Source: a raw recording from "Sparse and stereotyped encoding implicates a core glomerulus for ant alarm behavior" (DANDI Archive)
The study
The authors image odour-evoked calcium signals in the antennal lobe, the first smell centre of the brain, of living clonal raider ants (Ooceraea biroi). They ask how alarm pheromones are represented across its glomeruli and how alike this is between individuals.

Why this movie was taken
It is one of many recordings, in different ants, of alarm pheromones, general odorants or paraffin oil (control); nobody chose it for what it shows. This worker (97-104 days into adulthood) received 48% 6-methyl-5-hepten-2-one from 2.3 to 7.3 s. GCaMP6s in olfactory sensory neuron axons brightens as calcium rises. Two-photon imaging of the right lobe; up is lateral, right anterior, though the picture may be rotated or mirrored. Left: fluorescence, dim planes brightened up to 5-fold. Right: rise over the first two volumes, black (0% or less) to white (+208%); falls are not shown. Both are maximum projections of 8 of 33 planes (35-140 µm deep, 15 µm apart), so depth is lost. 40 volumes, about 1.2 s apart, 0 to 47.18 s; 0.385 µm per pixel. Sideways shifts were corrected; bleaching and depth drift were not. Movement or drift can cause speckle, patches or bright edges on the right.

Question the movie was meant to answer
Does fluorescence in the antennal lobe change around the odour pulse, and if so where, when and for how long?

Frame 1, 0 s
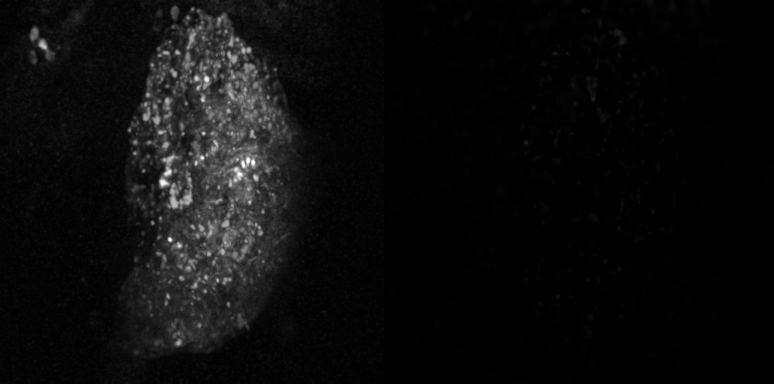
The antennal lobe is waiting in clean air, its sensory input at rest. Olfactory sensory neurons in the antenna send their axons here. In insects generally, axons carrying the same receptor converge on one glomerulus, where they contact projection neurons and local interneurons; this ant has roughly 500 glomeruli. GCaMP6s sits in the sensory axons, so the movie reports calcium in the input. When an odorant opens the receptor channels, spikes reach the terminals, voltage-gated calcium channels open, calcium rises and transmitter is released. The experiment will ask which glomeruli the ketone 6-methyl-5-hepten-2-one, an alarm pheromone, recruits from 2.3 s.

At rest, the axons already outline the lobe, through a diffuse neuropil glow and many bright puncta, most crowded laterally and through the middle. These are probably axon swellings or bundles seen end-on, and may reflect dense reporter, high resting calcium or autofluorescence; brightness alone does not show activity. Individual glomeruli are hard to separate because planes are overlaid. A few bright bodies outside the lobe, on the lateral-posterior side, cannot be identified here. The change map is almost empty, with only faint scattered specks, but this volume is half of its own baseline, so that mainly sets the reference rather than proving silence.

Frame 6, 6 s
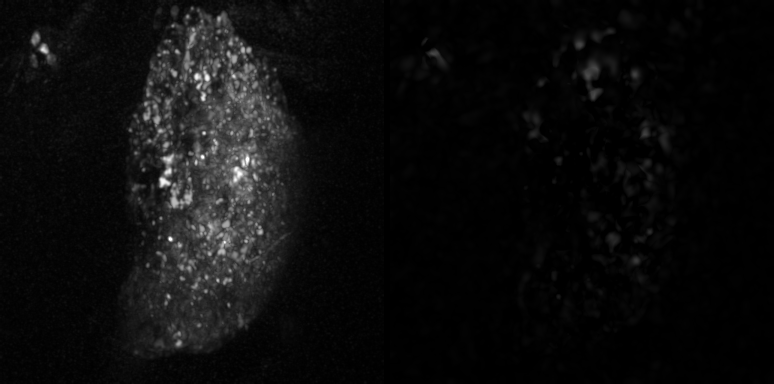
The sensory axons show at most a weak, patchy calcium rise, although the ketone has been on for almost four seconds; no broad region of the lobe has lit up. The clearest patches are a compact one in the lateral lobe and a smaller spot medial to the middle, present in the last three volumes. If real, they would fit a few receptor types being driven while most glomeruli stay near rest.

Small movements explain the lateral patch better. It brightens and weakens from one volume to the next, as do patches on the anterior side, and the pair of bright axon swellings beneath it flickers in the same way, having been there since 0 s. Cells or debris outside the lobe also show a streaked rise now, which no odour response in sensory axons would produce. Otherwise the puncta keep their baseline arrangement, so the tissue has barely moved overall. Real odour input should grow at one fixed place over successive volumes while its surroundings hold still; nothing has done so convincingly yet. A delay is not surprising, since in this lab's related recordings calcium responses typically appeared only after the fifth volume [PMC11265976].

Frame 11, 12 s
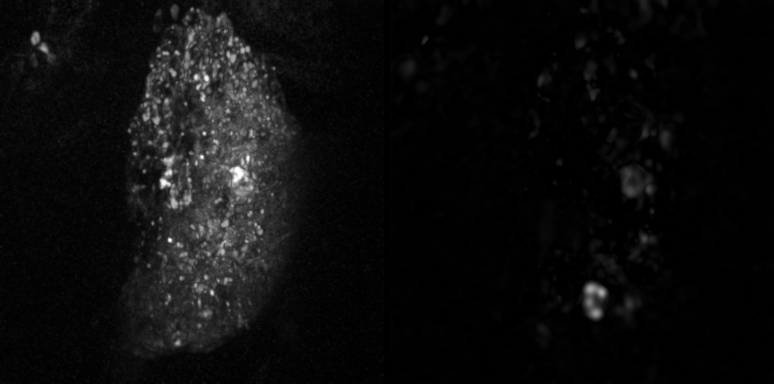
Sensory axons in two compact regions, each roughly 10 µm across and so about the size expected of a glomerulus, now show a convincing calcium rise, probably one or a few receptor types answering the ketone. The medial region is barely visible at 7 s, clear at 8 s, and strong from 10 s to now; a second, on the anterior side near mid-lobe, emerges at 8 s, peaks around 10-11 s and is slightly weaker now. Both also brighten by about a third in the fluorescence itself, while the puncta over the rest of the lobe keep almost exactly their resting arrangement. That makes movement a poor explanation, although a few swellings just beside the anterior region dim, so a small local shift is not excluded. The anterior region is a ring with a dim centre, which suits the honeybee, where sensory axons end in the glomerular rim and leave the core free [PMC3807565].

The rise became clear only as the pulse ended. Odour travel to the antenna, lingering odour and GCaMP6s's slow kinetics could explain this; related recordings measured the response peak in the ninth to fourteenth volumes [PMC11265976], so an off response need not be invoked.

The lateral patch vanished at 7 s and returned, in step with the bodies outside the lobe, as movement would.

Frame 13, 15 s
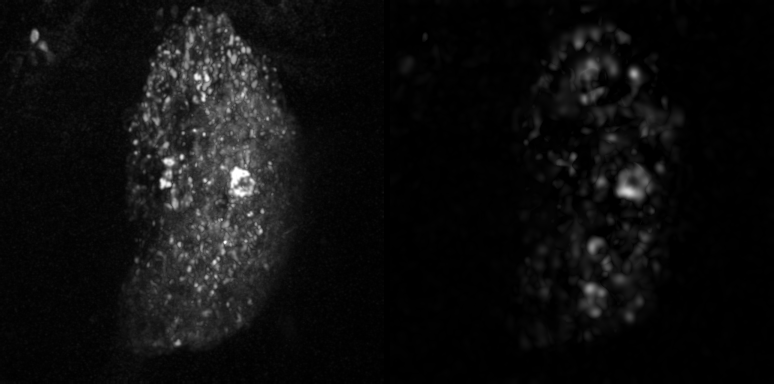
The brain now probably shifts in depth while two glomeruli are already responding, so movement is added to their calcium signal. From 13 s the apparent rise spreads as speckle and arcs over most of the lobe, strongest laterally by 15 s, and the puncta rearrange; the ring on the posterior side of mid-lobe breaks up. With planes 15 µm apart, a shift of a few micrometres would bring different axon swellings into view.

The anterior glomerulus brightens abruptly at 13 s and stays bright at 15 s, about six to eight seconds after the pulse. Its medial rim makes most of this jump, rising within the same volume in which the tissue shifts, so a densely labelled rim entering a plane explains the step better than renewed sensory firing. Its lateral-posterior cap was already bright before the shift and gains much less, so the earlier calcium response probably continues underneath. A smaller ring appears abruptly between the two regions and is ambiguous.

The medial glomerulus dims and fragments, which could be calcium recovery or its loss from the planes.

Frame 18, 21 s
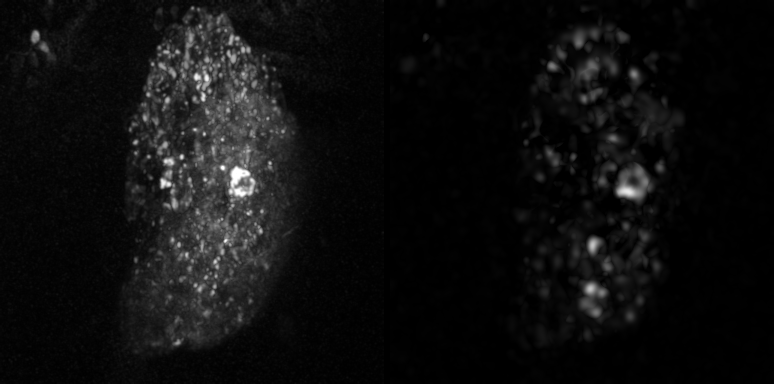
The brain is probably rocking in depth, carrying the same axons in and out of the sampled planes. At 16-17 s the lateral speckle fades and the small ring between the two regions nearly disappears; by 21 s both have returned almost to their 15 s state. Widespread axon firing would be unlikely to repeat so exactly, and the bodies outside the lobe streak at 18 s as well. Muscle or gut movement in the living ant is a possible cause.

The medial glomerulus does the opposite: it is brightest at 16-18 s, then dims and fragments by 21 s. So its dimming at 15 s was mostly loss from the planes rather than calcium recovery. Its strong signal about ten seconds after the pulse fits slow calcium clearance or lingering ketone.

The anterior glomerulus loses most of its medial rim signal at 17 s and regains it with the movement, so that rebound is poor evidence for renewed firing. Its lateral-posterior cap never goes dark: even at 17 s the glomerulus is about a third brighter than at rest, the level it had at 10-12 s before the shift. Sustained calcium in its sensory axons, with rocking superimposed, explains this better than rocking alone.

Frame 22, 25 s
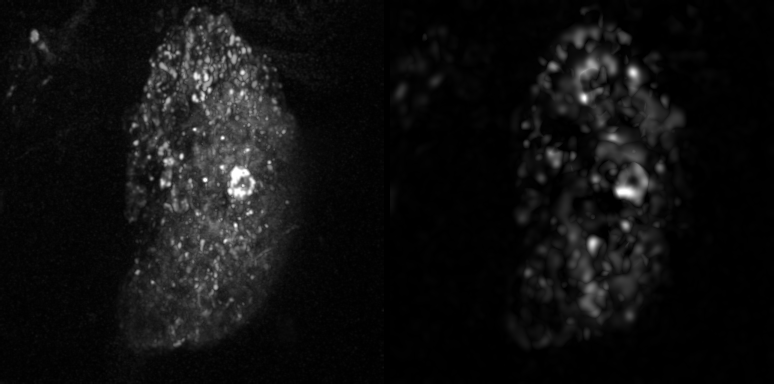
The antennal lobe rocks once more and then moves further than before, so most of the widespread change is probably displacement of the sensory axons rather than firing. At 22 s the tissue briefly returns toward its 16-17 s state: lateral speckle nearly vanishes, the small ring between the two regions fades, and the medial glomerulus becomes bright and compact. By 23 s all of this has reversed, and through 25 s the apparent rise strengthens and spreads medially. At 25 s faint streaks appear among the bodies outside the lobe while some of those bodies dim, which no odour response in sensory axons explains. A slow drift is therefore probably adding to the rocking.

The anterior glomerulus stays bright in both positions, about 15 s after the pulse, at roughly 60-75% above its resting fluorescence. Its medial rim brightens again with the displacement, but its lateral-posterior cap changes little, so calcium lingering in its axons remains the likelier basis of the signal. A diffuse band just lateral to it is visible even at 22 s and strengthens by 25 s, so it does not simply follow the rocking; at this delay slow drift is likelier than a new response.

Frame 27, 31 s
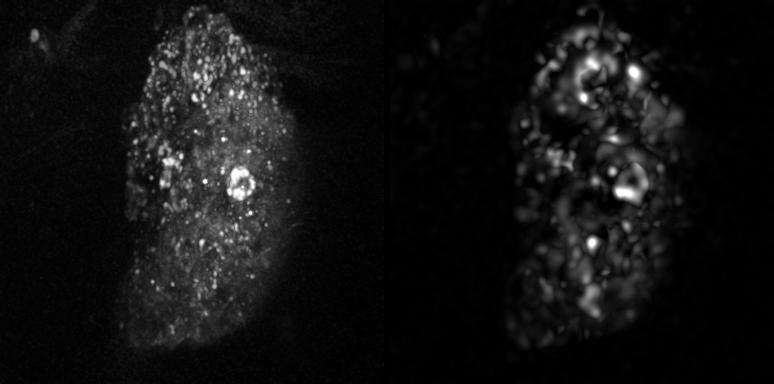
The antennal lobe has probably stopped rocking and now creeps slowly in depth in a displaced position. Through these six seconds the pattern of apparent rise over the sensory axons stays nearly the same and strengthens a little, with no return toward the 22 s state. New axon swellings entering the planes explain the small changes: from 29 s the patch on the posterior side of mid-lobe gains a side branch as its puncta regroup, and a compact spot strengthens just posterior to the anterior glomerulus. Meanwhile the streaked bodies outside the lobe fade.

The anterior glomerulus holds a plateau, about 75% above its resting fluorescence, with a bright medial rim and dim centre, and shows no visible decay by 31 s, some 24 s after the pulse. GCaMP6s itself usually falls within seconds once calcium clears, so a real signal this long would need ketone lingering at the antenna or prolonged firing. That is plausible: a second ketone recording from this ant, in which the lobe stays much steadier, also keeps a smaller rise at this place. Displacement still inflates the medial rim here, so the size of the plateau cannot be read as calcium alone.

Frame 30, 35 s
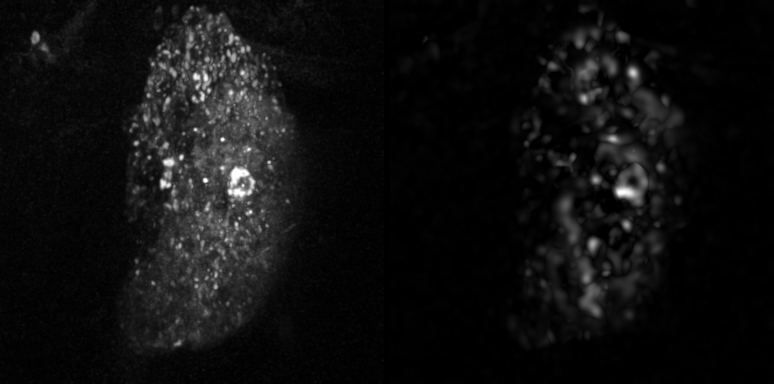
The antennal lobe holds its displaced position through 34 s, then shifts in depth again within a single volume. By 35 s the lateral speckle has weakened sharply, and the branched patch on the posterior side of mid-lobe and the compact spot beside the anterior glomerulus have nearly gone. The puncta also regroup, with the posterior mid-lobe cluster reduced to a few compact swellings. Many axons losing calcium together after a long plateau is unlikely; a partial swing back toward the 21-22 s position fits better.

At the same step, a diffuse curved band strengthens posterior and medial to the anterior glomerulus, and the band lateral to that glomerulus changes shape. Probably neuropil entering the planes explains both.

The anterior glomerulus keeps its bright medial rim and dim centre through the shift, about 28 s after the pulse, losing only a little fluorescence. Its rise therefore does not depend on this exact position, which favours calcium persisting in its sensory axons, with displacement adding to it.

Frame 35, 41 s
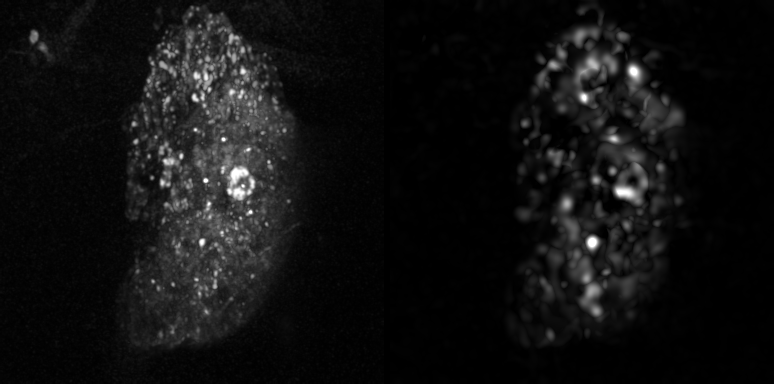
The antennal lobe creeps back over several volumes toward the displacement it held before 35 s, this time without an abrupt jump. On the posterior side of mid-lobe the patch of apparent rise partly returns at 36-38 s, then breaks into separate spots by 41 s; a compact spot reappears beside the anterior glomerulus by 38 s and lateral speckle thickens. The return of structures lost at 35 s supports repositioning over new sensory firing. A further compact spot appears at 36 s at the posterior end of the curved band and stays, probably another swelling brought into a plane.

The small body between the anterior and medial glomeruli, already bright from 23 to 34 s and dimmed by the 35 s shift, recovers gradually and is more intense than before at 40-41 s. A single punctum brightens with it in the fluorescence. Because it has come and gone with the tissue's position, it is probably one axon swelling re-entering a plane. A calcium rise there cannot be excluded, but more than 30 s after the ketone it has no clear link to the odour.

The anterior glomerulus keeps its bright medial rim and remains about 60% above rest, slightly below its level at 25-31 s, as a slowly declining calcium signal would, although the changed position may contribute.

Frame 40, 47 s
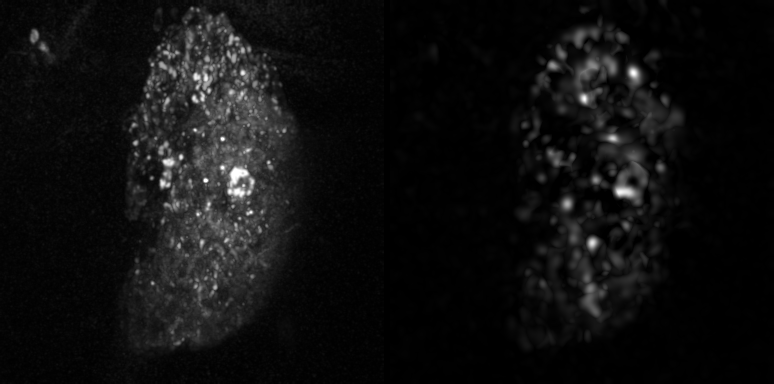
The antennal lobe holds its position until about 44 s, then probably eases a little in depth, taking some sensory axon swellings out of the sampled planes. The small body between the two glomeruli stays intense through 44 s, then fades by 46-47 s as its punctum dims in the fluorescence. Over the same volumes the medial glomerulus and nearby speckle weaken, while the ring of puncta at the anterior glomerulus regroups toward a bright cap on its lateral-posterior side. These joint changes favour movement, although calcium falling in that one swelling cannot be excluded.

The recording ends about 40 s after the pulse with the anterior glomerulus still bright, roughly 50% above its resting fluorescence and down by about a third from its 25-29 s plateau. It began to rise while the tissue was still, never went dark through the rocking, and now declines slowly, so it is good though not conclusive evidence of ketone-driven input; bleaching and displacement may account for part of the decline. The medial glomerulus, rising at 8-10 s and strongest at 16-18 s, is a second candidate with similar onset. This recording cannot establish either response's full duration.

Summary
Olfactory sensory neurons carry odour signals from the antenna into antennal-lobe glomeruli. Spikes let calcium into their terminals, releasing transmitter, and GCaMP6s reports this presynaptic calcium. At 0 s the axons show their resting fluorescence, with bright puncta across the lobe. During the ketone pulse (2.3-7.3 s) they show only weak, patchy rises, some of which look like movement. Two compact, glomerulus-sized regions, one anterior and one medial, become clear at about 8 s and are both about a third brighter than at rest by 10-12 s, while the rest of the lobe keeps its resting arrangement. From 13 s the lobe probably shifts repeatedly in depth: puncta rearrange, speckle spreads, and several structures fade and return together around 16-17 and 22 s. From 23 s it stays mostly displaced, with further shifts at 35 s, through 41 s and after 44 s. The medial region is strongest at 16-18 s, then becomes fragmented and weaker. The anterior glomerulus never goes dark: it reaches a plateau of about 75% above rest at 25-29 s and is still about 50% above rest at 47 s. No widespread recruitment of glomeruli appears.

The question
Yes for place and onset, only partly for duration. Fluorescence rises in two compact regions, clear at 8 s and strong by 10-12 s, while most of the lobe stays dark in the change map. The surrounding puncta do not rearrange until 13 s, so calcium explains this onset better than drift. The delay fits this preparation: in related recordings responses typically appeared after the fifth volume and were measured at their peak in the ninth to fourteenth [PMC11265976]. Only a few responding regions is also expected, since other alarm pheromones typically activated a handful of about 500 glomeruli there. The anterior rise lasts to the end, but displacement inflates its medial rim, so neither its size nor its full duration can be measured. The medial rise cannot be timed after about 18 s, and falls are hidden. In a second ketone recording from this ant a smaller, lasting rise appears at the same anterior place while the lobe is much steadier; two other ants given this ketone each show one compact, lasting rise on the anterior side from about 8-11 s; and in this ant's recording with a different alarm pheromone, 4-methyl-3-heptanol, that anterior place shows no rise. No paraffin-oil trial was compared.

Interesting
First, the anterior glomerulus stays bright for some 40 s after a five-second pulse. Lingering ketone at the antenna or prolonged firing are the likeliest causes, with displacement adding to the signal. My confidence that the response is real is moderate to good; confidence in its duration is moderate. Repeated ketone and paraffin-oil pulses in the same ant, with odour-arrival measurements and a calcium-insensitive second marker, would test it.

Second, the anterior glomerulus shows a bright rim and dim centre, already at 10-11 s and most clearly from 25 s. Sensory axons may end mainly in its rim, as in honeybees, where the glomerular core lacks their endings [PMC3807565]. I am fairly confident of the ring, but less of the anatomy, because depth is projected. Finely spaced stacks with synaptic and projection-neuron labels would test this.

Third, the strongest shifts begin about six seconds after odour offset. The ketone might trigger muscle or gut movement, but the second ketone recording from this ant shows no comparable shift, so coincidence is likelier. Recording muscle activity and brain position across ketone and control trials would distinguish these.

